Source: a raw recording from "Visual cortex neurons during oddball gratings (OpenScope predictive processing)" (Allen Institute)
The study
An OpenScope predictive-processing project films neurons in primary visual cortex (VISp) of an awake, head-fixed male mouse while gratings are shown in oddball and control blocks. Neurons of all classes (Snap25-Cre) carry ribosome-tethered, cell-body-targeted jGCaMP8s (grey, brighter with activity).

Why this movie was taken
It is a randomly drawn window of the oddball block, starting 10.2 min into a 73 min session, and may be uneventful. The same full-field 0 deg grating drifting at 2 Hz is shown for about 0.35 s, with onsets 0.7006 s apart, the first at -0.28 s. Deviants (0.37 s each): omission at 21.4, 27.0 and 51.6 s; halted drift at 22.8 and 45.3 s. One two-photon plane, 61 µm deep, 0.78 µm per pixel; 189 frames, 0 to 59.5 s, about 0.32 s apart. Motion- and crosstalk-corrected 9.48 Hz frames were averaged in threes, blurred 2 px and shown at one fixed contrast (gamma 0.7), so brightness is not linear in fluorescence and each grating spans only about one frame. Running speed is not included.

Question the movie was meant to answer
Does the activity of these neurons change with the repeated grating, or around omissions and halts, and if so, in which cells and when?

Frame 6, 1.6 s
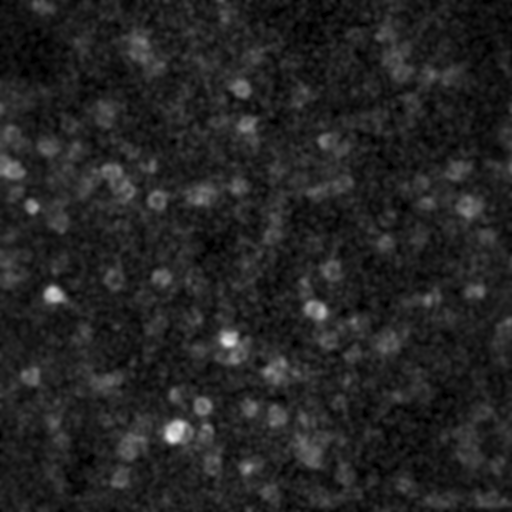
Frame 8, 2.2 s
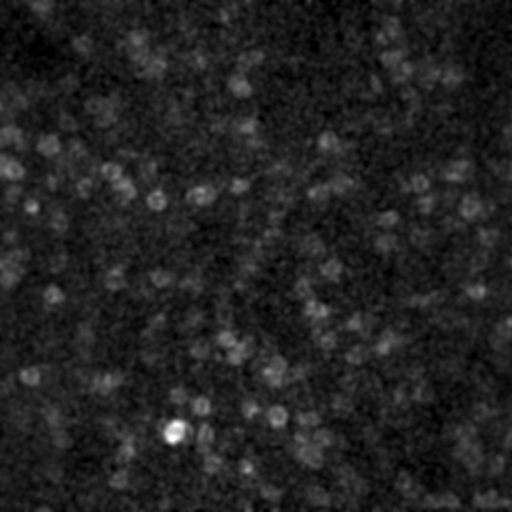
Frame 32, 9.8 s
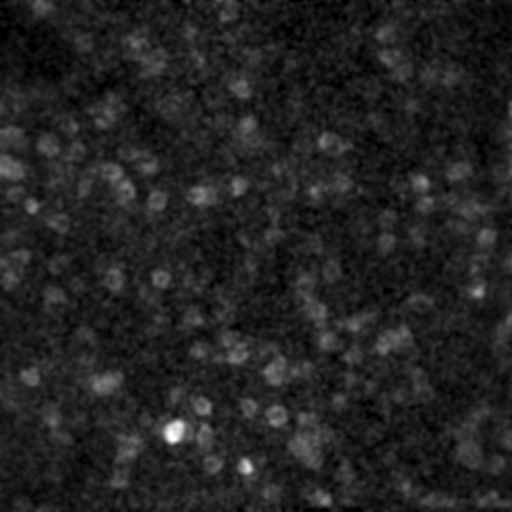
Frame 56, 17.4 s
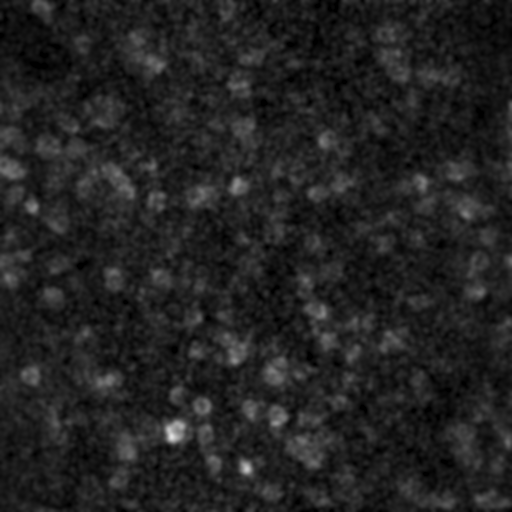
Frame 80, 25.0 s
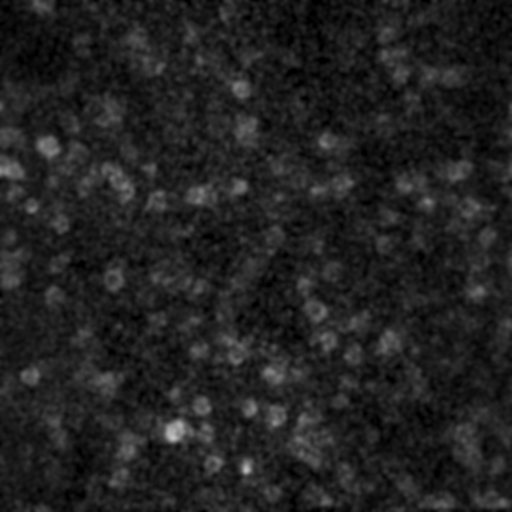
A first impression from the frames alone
A sparse set of distant neurons recurs together shortly after grating offset, without deviants. Seen by eye: the left soma and the soma right of the middle are both raised at about 1.6, 5.1, 44.3, 50.0 and 52.9 s. The upper-patch soma joins at 1.6, 5.1 and 50.0 s. The notes treated these as separate flares. Calculated from the stimulus timing, all five moments fall about 0.44-0.59 s after a grating onset, i.e. about 0.1-0.25 s after its offset. The cells skip most cycles. Inference: a stochastic OFF-type ensemble, with correlated all-or-none recruitment, would explain both the shared timing and the many misses. Some rings sharpen at 50.0 s, so axial movement could inflate that instance, and selected frames could bias the pattern.

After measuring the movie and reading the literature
Few distant neurons co-fire; offset locking unproven
In a mouse visual cortex movie, two distant cells brighten together in 8 of 189 frames, more than stimulus timing and slow state changes predict, but the named three-cell group does not recur in the two other movies, and nothing here shows that the end of the grating triggers it.

The test that the claim most needs, separating a response to grating offset from a late response to the grating itself, cannot be run on these movies. Frames average 0.32 s, the grating is on and off for 0.35 s each, and the label convention leaves about 0.1 s unknown. The test that could be run came out against the claim: 5 of 8 joint frames fall at 0.44-0.59 s after onset, where the two cells' own timing predicts 70%.

What is seen: the left soma L and the mid-right soma R are jointly raised in 8 of 189 frames. Of the reader's five, three are clear (6, 141, 159), one is weak (17), and at 168 only L is raised. Four joint frames were not listed. Those (4, 114, 123, 175) spread the timing to 0.0-0.54 s.

Shuffles keeping grating phase and activity within 10 s give an L-R correlation of 0.32; 0.57 is observed, more excess than 99.7% of random distant pairs. Over half of the correlation is thus a slow envelope shared by L, R and the upper soma U. L-U does not pass. The null is somewhat lenient: 4-5% of random pairs pass a nominal 1% level.

The L-R-U triplet recurs in 0 of 2 other movies, and L-R is equivocal in both, passing one of two shuffles in each. R instead recurs with an unlisted soma, M, in both (r 0.35, 0.69), and L-R-M joint frames exceed the null at z>2 in all three windows, though not at higher thresholds in window2.

R and M fire at the time of the phase-tuned population; in the control block most of their peaks fall while a grating is on. L alone is late, in the oddball blocks only. Amplitudes are graded, so all-or-none recruitment is not shown.

Could processing have produced it? Averaging in threes merges events up to 0.3 s apart, so "together" means only within one such frame, and it smears timing. Motion-corrected planes do not remove axial movement: the three clearest joint frames are among the poorer-matched (1st-11th percentile), although correlations survive regressing image match. Excerpting frames for the reader shaped the apparent timing; 60 s windows limit event counts.

I infer unreliable grating responses in cells sharing tuning or input, scaled by state. Tuning, connectivity and running are untested, in one mouse and plane. The nearest opened paper, PMC8376248, already reports coactive L2/3 groups during a repeated grating beyond shuffles; PMC11015011 reports single-cell unreliability. Only post-offset recruitment would be new, and it is not shown.

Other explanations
1. Stochastic OFF-type ensemble (about 5%). For: L prefers 0.59±0.06 and 0.58±0.04 s in the oddball windows (8 of 12 and 5 of 12 peaks at 0.44-0.59 s), and M in window2 has 6 of 7. Against: L&R frames add no locking beyond single-cell tuning (5/8 vs 70%; 2/5 vs 47% in window2); control-block timing is earlier (L 0.42 s). The needed test, varied grating duration or 9.48 Hz onset/offset timing, cannot be run: frames span 0.32 s and label convention is unknown by about 0.1 s. Six omission slots are underpowered: R and M at most z 1.5; L has one peak (z 4.1, window2 f55) with no grating in that slot.

2. Fast-coupled R-M pair, or L-R-M trio, not tied to offset (about 20% as main account). For: R-M beats frame and whole-cycle shuffles in 3 of 3 windows, 99.0-99.8th percentile of random pairs; L&R&M frames at z>2 are 5 vs 1.8, 2 vs 0.34, 4 vs 0.87 (p 0.005, 0.035, 0.0045). Against: in window2 the trio is gone at z>2.5 (1 vs 0.25, p=0.23) and z>3; L-M fails whole-cycle shuffling there (p=0.09); shared tuning would give the same.

3. Axial motion or shared optical signal (about 5%). For: the three best frames have low image match; the brightest cell dims in f141 and f159. Against: L-R stays 0.45 and R-M 0.51 after regressing out population mean and image match.

4. Chance selection: plausible for U; unlikely for L-R in window 1 (still post hoc); not for R-M in windows 2 and 3.

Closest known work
Nearest: PMC8376248 (opened by keyword passages; eLife 2021). Same: coactive groups in awake mouse V1 L2/3, during one repeated grating direction and spontaneously, beyond shuffles. Differs: 2 s gratings at 1-5 s intervals, pyramidal-cell GCaMP6, whole ensembles; no offset-locking test in the passages read. What is left as new: only a post-grating recruited set, which is not shown here.

PMC11015011 (opened by passages; Nat Commun 2024). Same: unreliable single V1 neurons within stimulus-evoked ensembles; interstimulus-tuned cells are a listed class. Differs: 'offsemble' means inactivated cells, not OFF responders.

PMC9899252 (opened by passages): RiboL1-jGCaMP8 nearly excluded from neuropil, so shared neuropil is an unlikely source.

PMC5030095 (abstract only): locomotion raises V1 pyramidal visual responses. PMC10849505 (abstract only): V1 activity at omitted stimuli; a different phenomenon.

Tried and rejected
- U2 (241,88) as the upper soma: not coupled to L or R (r 0.07, 0.10).
- L/R/U as the leading ensemble of the field: many distant pairs in another set of cells exceed it in every window, e.g. (32,207)-(150,167), r 0.68, 0.73, 0.58. Those traces look slower; cell class unknown.
- Joint frames being more offset-locked than single cells: not so.
- Rayleigh tests, window 1: L p=0.002, R p=0.08, U p=0.3.
- Lateral motion: at most 0.3 px in any window.
- Omissions as ON/OFF test: underpowered.
- Positive control for timing: 18-21 of 126 cells phase-tuned at p<0.05 per window, about 6 expected.
- Correction to my first draft: it said three unlisted joint frames; there are four. It also under-reported L-R-M trio counts and claimed 'largely excluded' chance for L-R without a null calibration.

